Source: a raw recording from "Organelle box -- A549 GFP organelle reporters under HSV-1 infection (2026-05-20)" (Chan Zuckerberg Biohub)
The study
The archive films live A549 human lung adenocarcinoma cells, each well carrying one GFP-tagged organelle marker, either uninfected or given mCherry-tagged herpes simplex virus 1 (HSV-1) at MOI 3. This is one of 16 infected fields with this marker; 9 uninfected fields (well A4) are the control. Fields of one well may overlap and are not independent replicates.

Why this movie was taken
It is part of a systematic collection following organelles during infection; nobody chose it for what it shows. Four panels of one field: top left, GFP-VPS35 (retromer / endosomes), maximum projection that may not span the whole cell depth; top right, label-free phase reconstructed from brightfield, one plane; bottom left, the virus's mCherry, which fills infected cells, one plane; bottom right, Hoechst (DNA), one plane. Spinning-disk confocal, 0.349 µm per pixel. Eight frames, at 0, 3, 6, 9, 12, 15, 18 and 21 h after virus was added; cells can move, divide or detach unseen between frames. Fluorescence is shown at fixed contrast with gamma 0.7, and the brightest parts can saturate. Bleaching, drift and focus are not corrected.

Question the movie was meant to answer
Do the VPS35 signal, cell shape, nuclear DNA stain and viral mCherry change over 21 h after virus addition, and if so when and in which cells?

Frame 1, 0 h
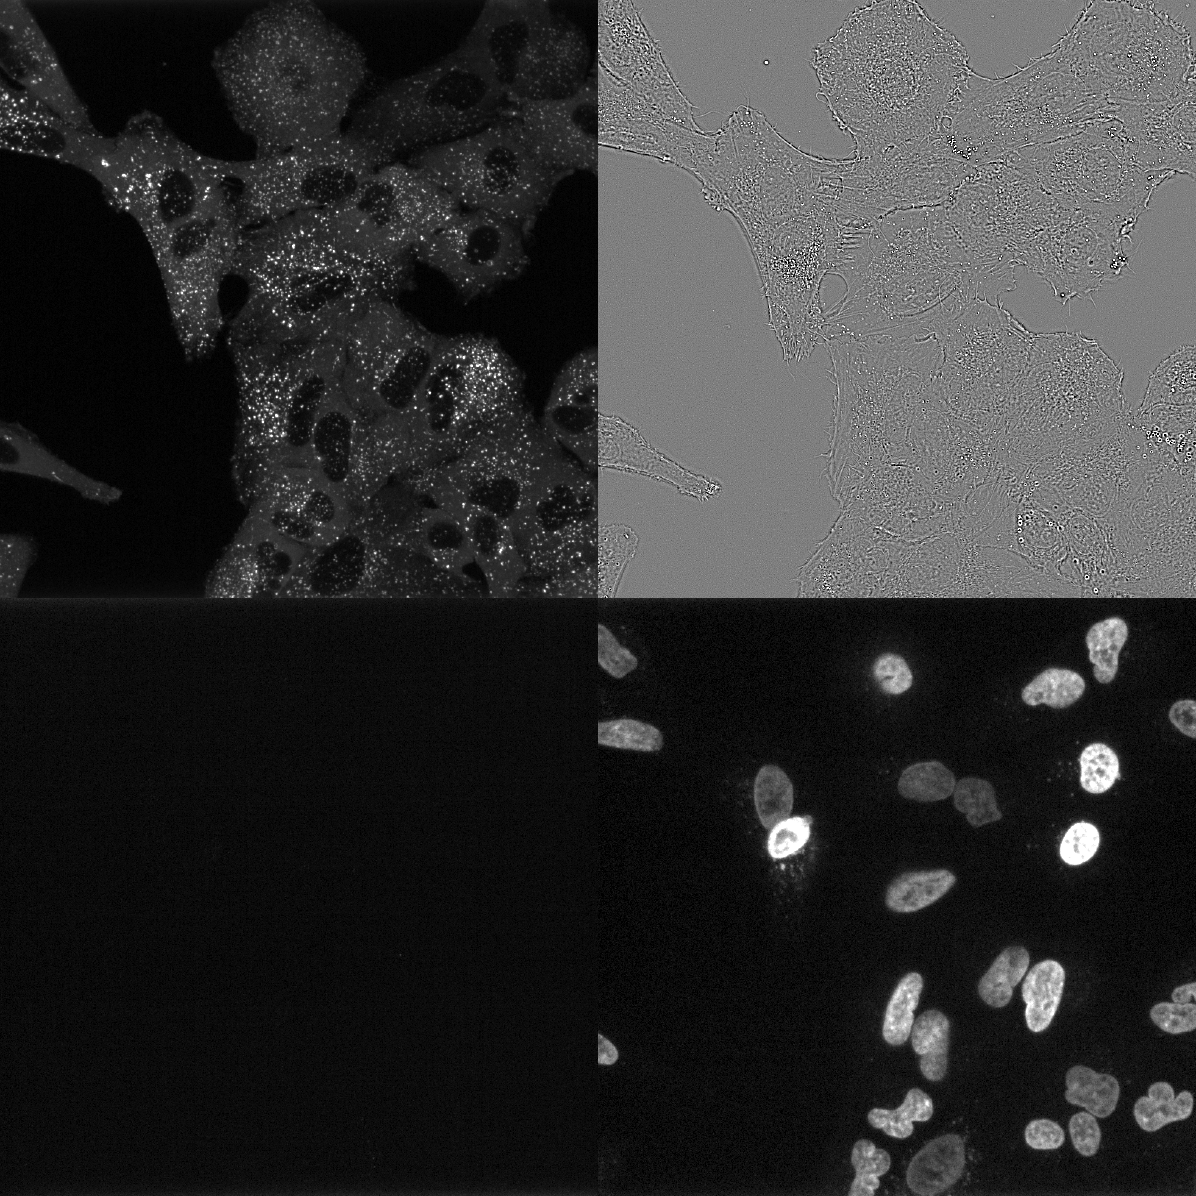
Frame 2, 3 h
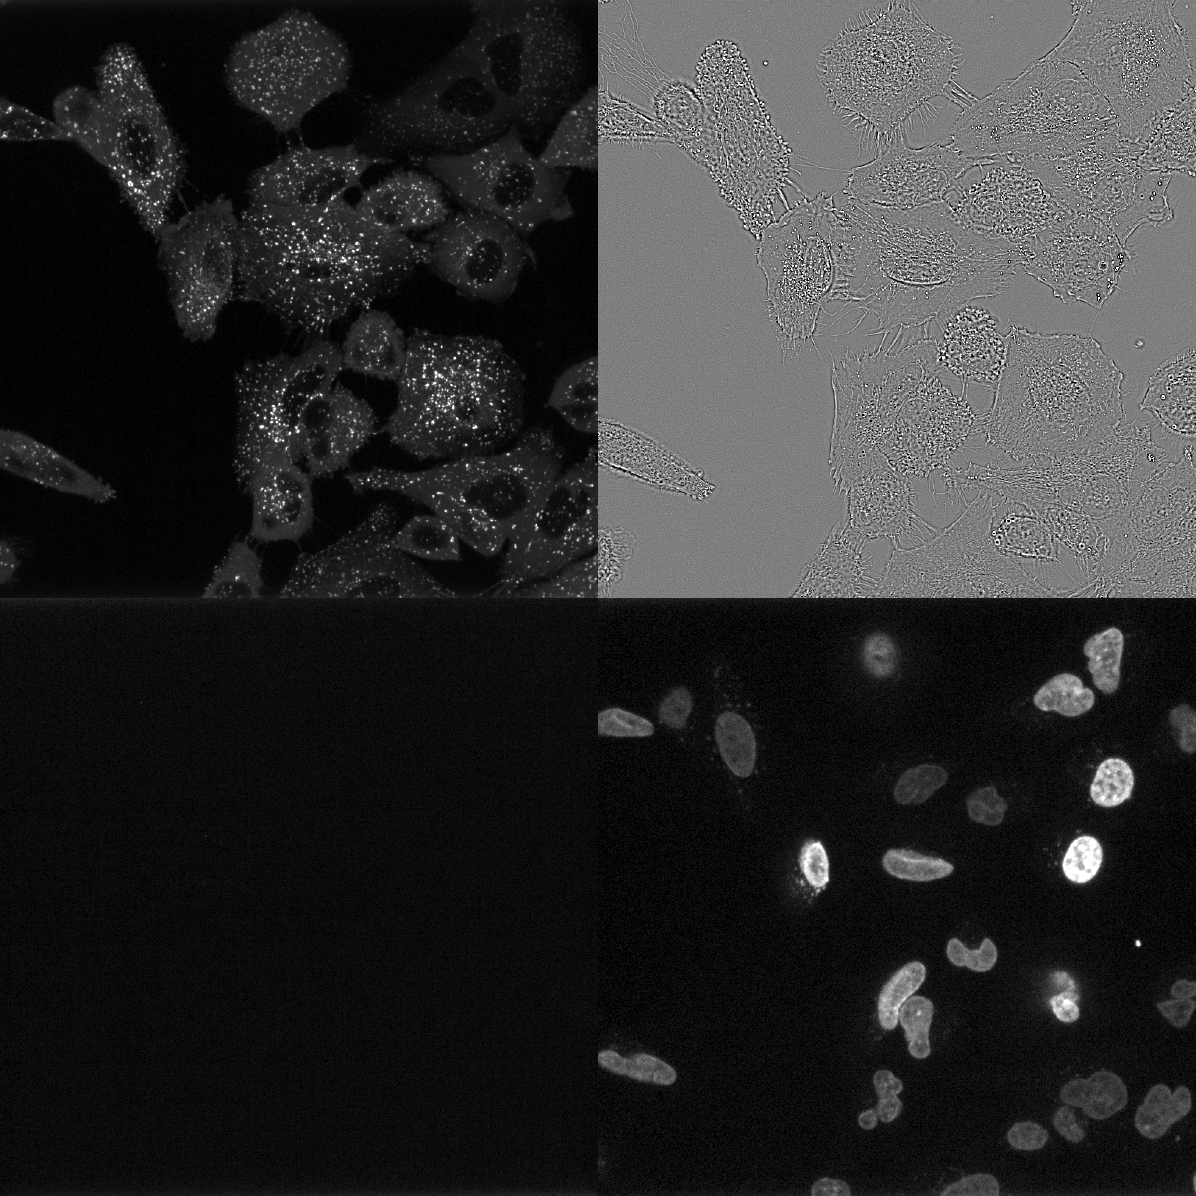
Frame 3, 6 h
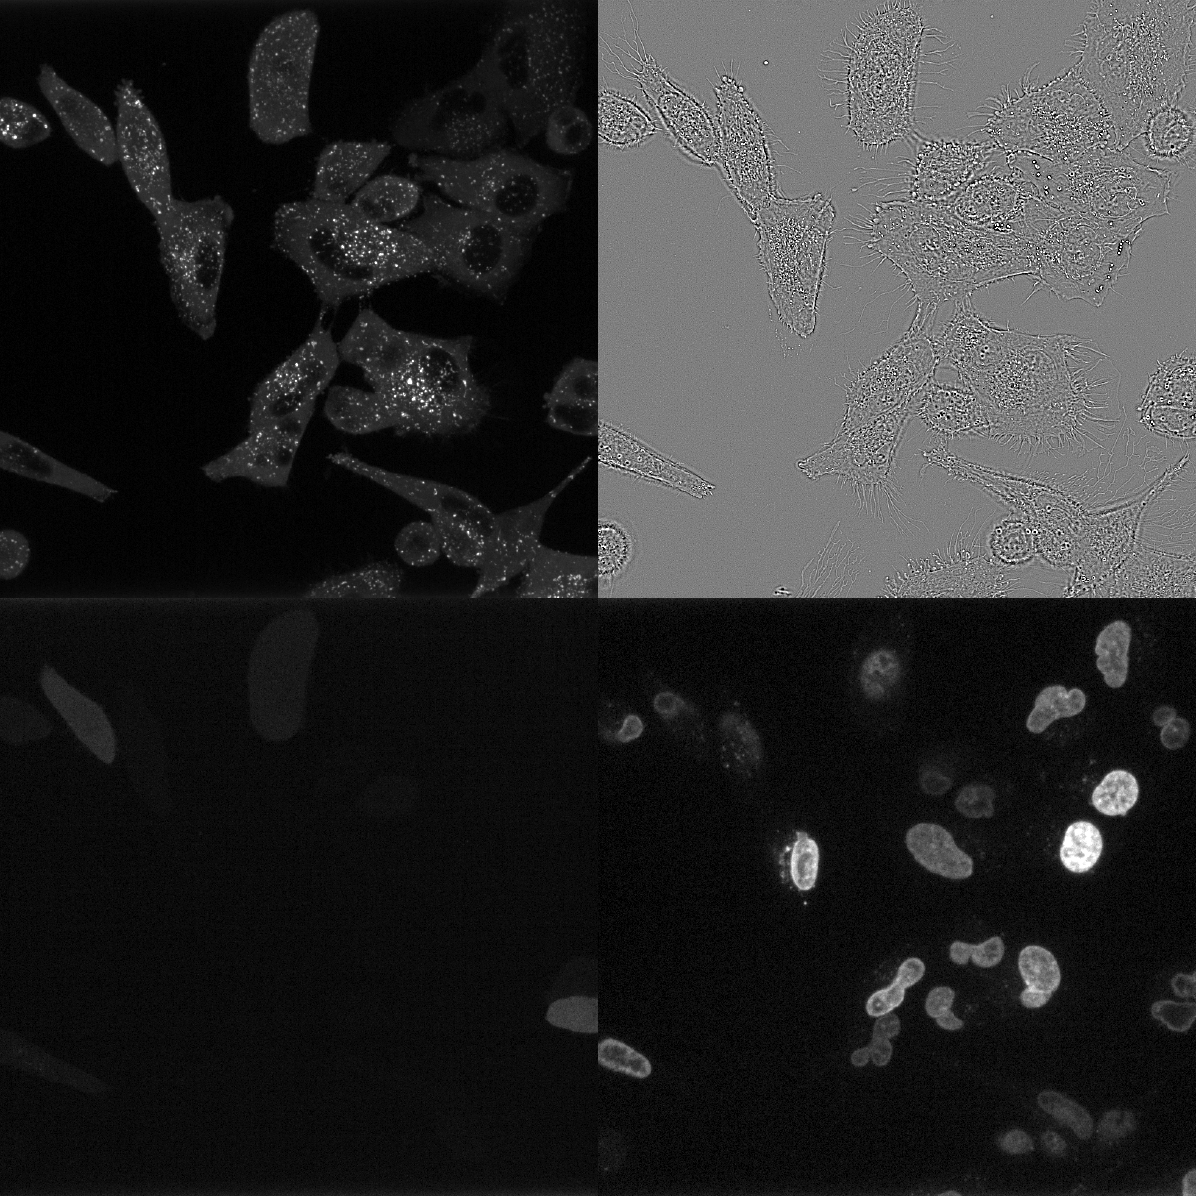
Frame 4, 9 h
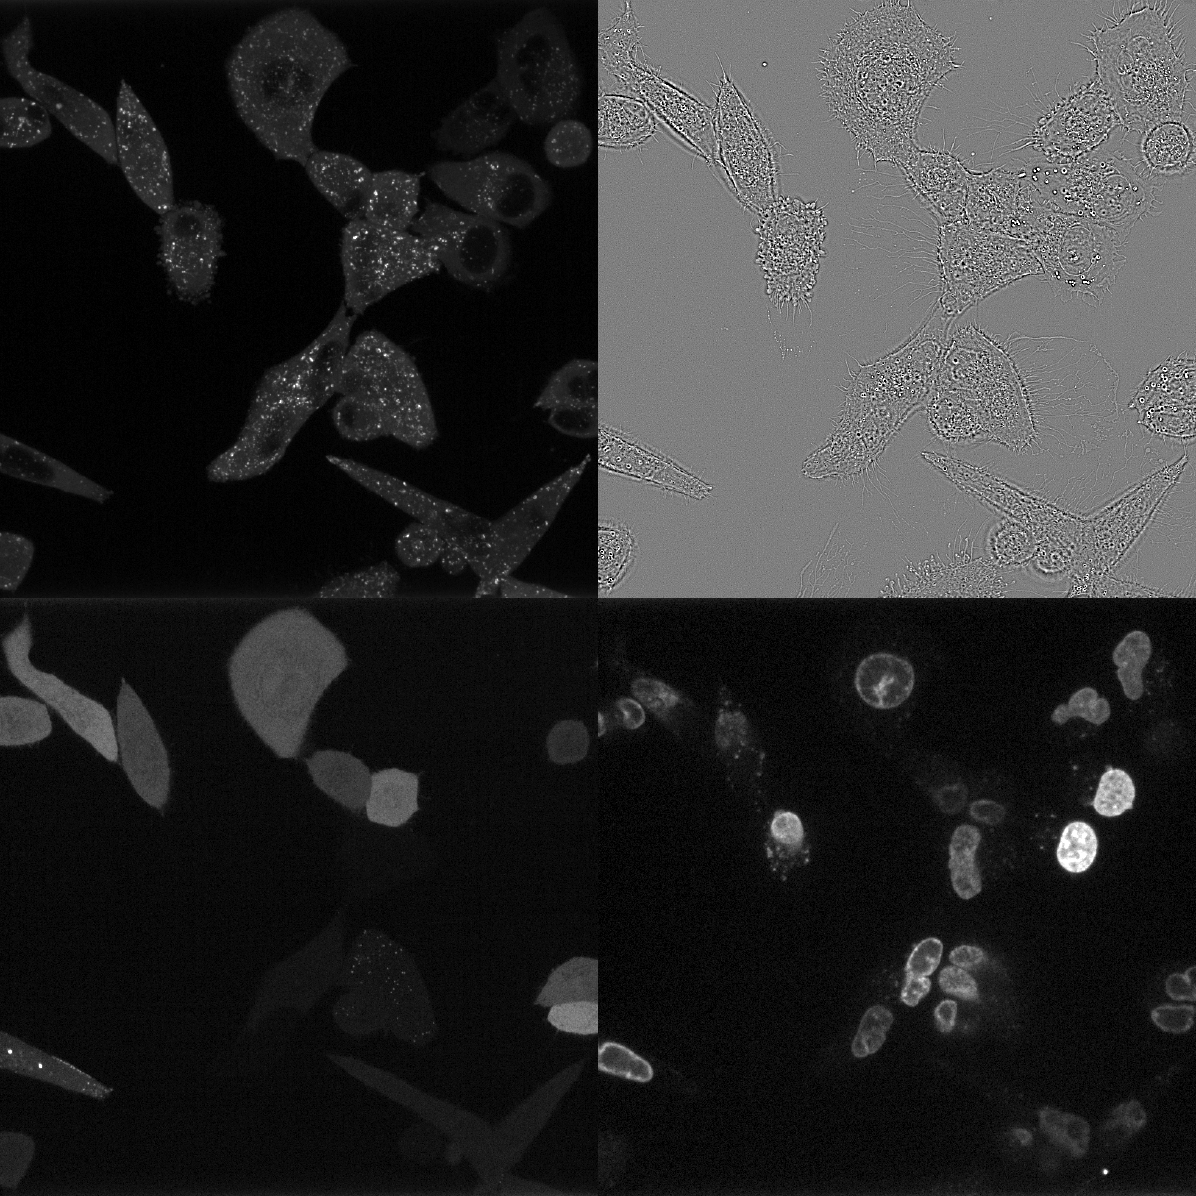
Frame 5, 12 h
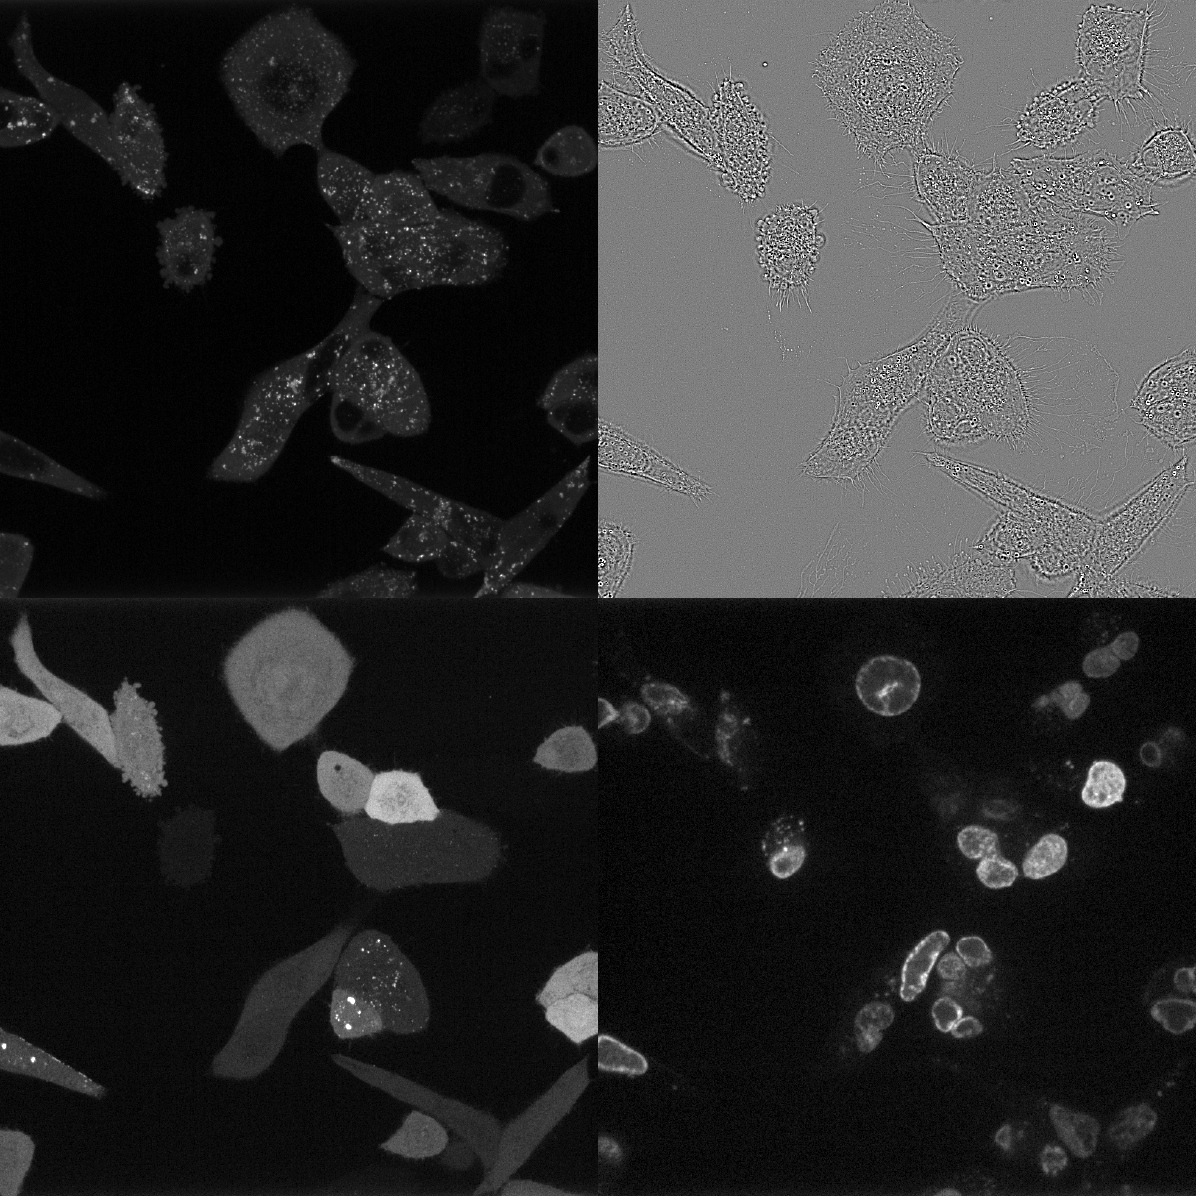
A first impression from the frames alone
The three Hoechst-brightest cells all express viral mCherry late. All three cells with exceptional Hoechst at 0 h lack clear mCherry at 9 h, when many neighbours express it. The left-of-centre cell becomes faint at 12 h, the right-of-centre cell at 15 h, and the third shows mCherry only once it appears joined to the central cell at 12 h. The notes treat these nuclei as curiosities and do not link the stain to timing. Hoechst binds AT-rich DNA and can impede transcription or replication, so a heavy dye load could delay the virus. Alternatively, stress, cell-cycle state, high ploidy or weak dye efflux could raise Hoechst and slow infection independently. With three cells this may be chance, and the last upper-right cells are late without exceptional stain. If it is general, the live DNA dye biases infection timing across the archive.

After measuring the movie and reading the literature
Most heavily dye-stained cells show virus signal late
In four fields of one infected well, all 11 tracked nuclei that were stained most strongly by the live DNA dye at the start had no clear viral fluorescence at 9 hours, when 64 of 83 other nuclei had it; whether the dye or the state of those cells causes the delay is untested.

What cannot be tested here comes first: no movie changes the dye, blocks its efflux or marks cell cycle, so cause is open. All infected fields come from one well.

The first reader saw three cells with unusually strong Hoechst at 0 h whose viral mCherry came late. That is right. They are the brightest tracked nuclei of the field, 2.4-2.9 times the median, and at background mCherry at 9 h, when 18 of 22 others are positive. The left cell rises from 12 h and the right cell from 15 h; the third is positive at 12 h only within a syncytium, so it cannot be timed alone.

I tracked 94 nuclei in four fields. Of 11 extreme nuclei none was positive at 9 h, against 64 of 83 others, and none at 6 h against 30 of 83. My cut was set after looking, but taking the top two nuclei per field gives 0 of 8 against 64 of 86, and automatic position-only linking gives 0 of 8 against 52 of 68. Seven spatial units instead of 11 nuclei still gives p 9e-5. All 11 lie in cells that turn positive by 18 h: a delay, not resistance.

Several measurements limit this. Only 7 of 11 are clearly below their nearest ordinary neighbours; crowding itself goes with less mCherry, though matched counts still differ. Nuclei at 0.5-0.7 are positive in 3 of 6, and below 0.5 there is no consistent trend. One ambiguous bright nucleus may have belonged to an early red cell. By 12 h same-frame brightness no longer separates cells. Clipping of faint mCherry, single planes and saturation are real limits but would not single out the brightest nuclei as late.

Bright nuclei also occur in uninfected wells at 0 h, so the virus does not make them. Intensity two to three times the median at ordinary area suggests uptake, retention or compaction (inference); A549 cells differ in ABCG2-dependent Hoechst retention. Related compounds inhibit other DNA viruses, but the nearest direct test, Hoechst 33342 at 20-200 nM, left HSV-1 expression unchanged in HeLa, and onset near 4.4 h was measured under 2.5 µg/ml Hoechst. Neither examines the most loaded cells, and this archive's dose is not stated. Cell cycle, density and motility influence HSV-1 in one study, not cell cycle or size in another. I favour cell state over dye, about 50 to 33.

I found no report linking per-cell Hoechst load to HSV-1 onset. Deciding test: vary or omit dye at fixed MOI, and block ABCG2.

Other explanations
1. Dye impedes the virus directly (about 33%). For: confined to extreme loads; in the main syncytium the bright nucleus is still evenly textured at 15 h when partners are rimmed (n=1); bisbenzimides inhibit poxviruses and cytomegalovirus. Against: Hoechst 33342 at 20-200 nM did not significantly change HSV-1 reporter expression in HeLa at 6-8 h, MOI 5; HSV-1 onset at about 263 min median was timed with 2.5 µg/ml Hoechst in the medium; no graded relation in ordinary nuclei. Dose here is not given.
2. Cell state (about 50%). For: A549 cells vary in ABCG2-dependent Hoechst retention; S against G2/M, density and motility affect HSV-1 expression. Against: HSV-1 heterogeneity reported independent of cell cycle and size in HeLa and A549. Bright nuclei have 2.2-3.2 times the median intensity at area ratio 0.73-1.46, so DNA content alone is an unlikely cause of the brightness in most. Not testable here.
3. Neighbourhood, clustering, chance (about 17%). Bright nuclei have more neighbours (2.2 vs 1.3), and crowding goes with less mCherry (rho -0.29). Against nearest ordinary neighbours only 7 of 11 are clearly lower; 4 of 11 (right-hand main cell, two in B_4_12, one in B_4_7) are equal or differ by 0.001. For crowding as whole cause to hold, matched counts should equalise: at 0-2 neighbours 0 of 6 bright against 57 of 74.
4. Virus brightens nuclei: unlikely; measured at 0 h and present in uninfected wells.
5. Tracking bias: position-only linking gives the same result.
6. Light damage in heavily dyed nuclei: cannot be separated from dye load.

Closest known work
Nearest: PMC5571260 (opened): Hoechst 33342 inhibits poxviruses but at 20-200 nM does not significantly change HSV-1 GFP in HeLa. Same dye and virus; population measure at fixed dose, not per-cell load. It counts against the dye mechanism at low dose. What is left as new is the per-cell link between extreme Hoechst load at 0 h and late HSV-1 mCherry.
PMC10986486 (opened): related bisbenzimides inhibit poxviruses; cites cytomegalovirus inhibition and no effect of Hoechst 33342 on HSV-1.
PMC5676043 (opened): time-lapse HSV-1; cell cycle, density and motility predict expression at 9 h (S 36.1% vs G2/M 14.8%); passages read use no dye brightness.
PMC5671993 (opened): HSV-1 mCherry onset timed in Hoechst-stained cells; dye used for tracking, no stain-onset relation in passages read.
PMC10374626 (opened): HSV-1 heterogeneity independent of cell cycle and size; fixed-cell DAPI.
PMC5113006 (opened): A549 ABCG2 and Hoechst heterogeneity; no virus.
PMC11468280 (opened): abstract says 57 nM Hoechst significantly inhibits proliferation; a passage calls the reduction at that dose slight and insignificant; no HSV-1.
PMC12716813 (not opened): bisbenzimide against cytomegalovirus.

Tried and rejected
Graded dose-response in ordinary nuclei: not consistent between fields. Nuclear area and GFP level: no relation with 9 h mCherry. Hoechst texture sharpness does go with more mCherry (rho 0.29), but Hoechst keeps rho -0.37 after it. Crowding as the whole cause: rejected by matched permutation. Virus-caused brightening: rejected. Same-frame comparison without tracking: at 6 h 1 of 12 top-decile nuclei positive against 33 of 102; at 9 h 3 of 10 against 64 of 85; at 12 h no difference, 10 of 11 against 86 of 94; confounded because infection dims nuclei, and the 12 h result fits delay. An ambiguous bright nucleus lost after 0 h in B_4_12 (label 12), perhaps an early very red cell, was tested as a worst case. Not measured: division of bright nuclei in uninfected wells. Search for Hoechst-high or side-population cells and HSV-1 found no match.

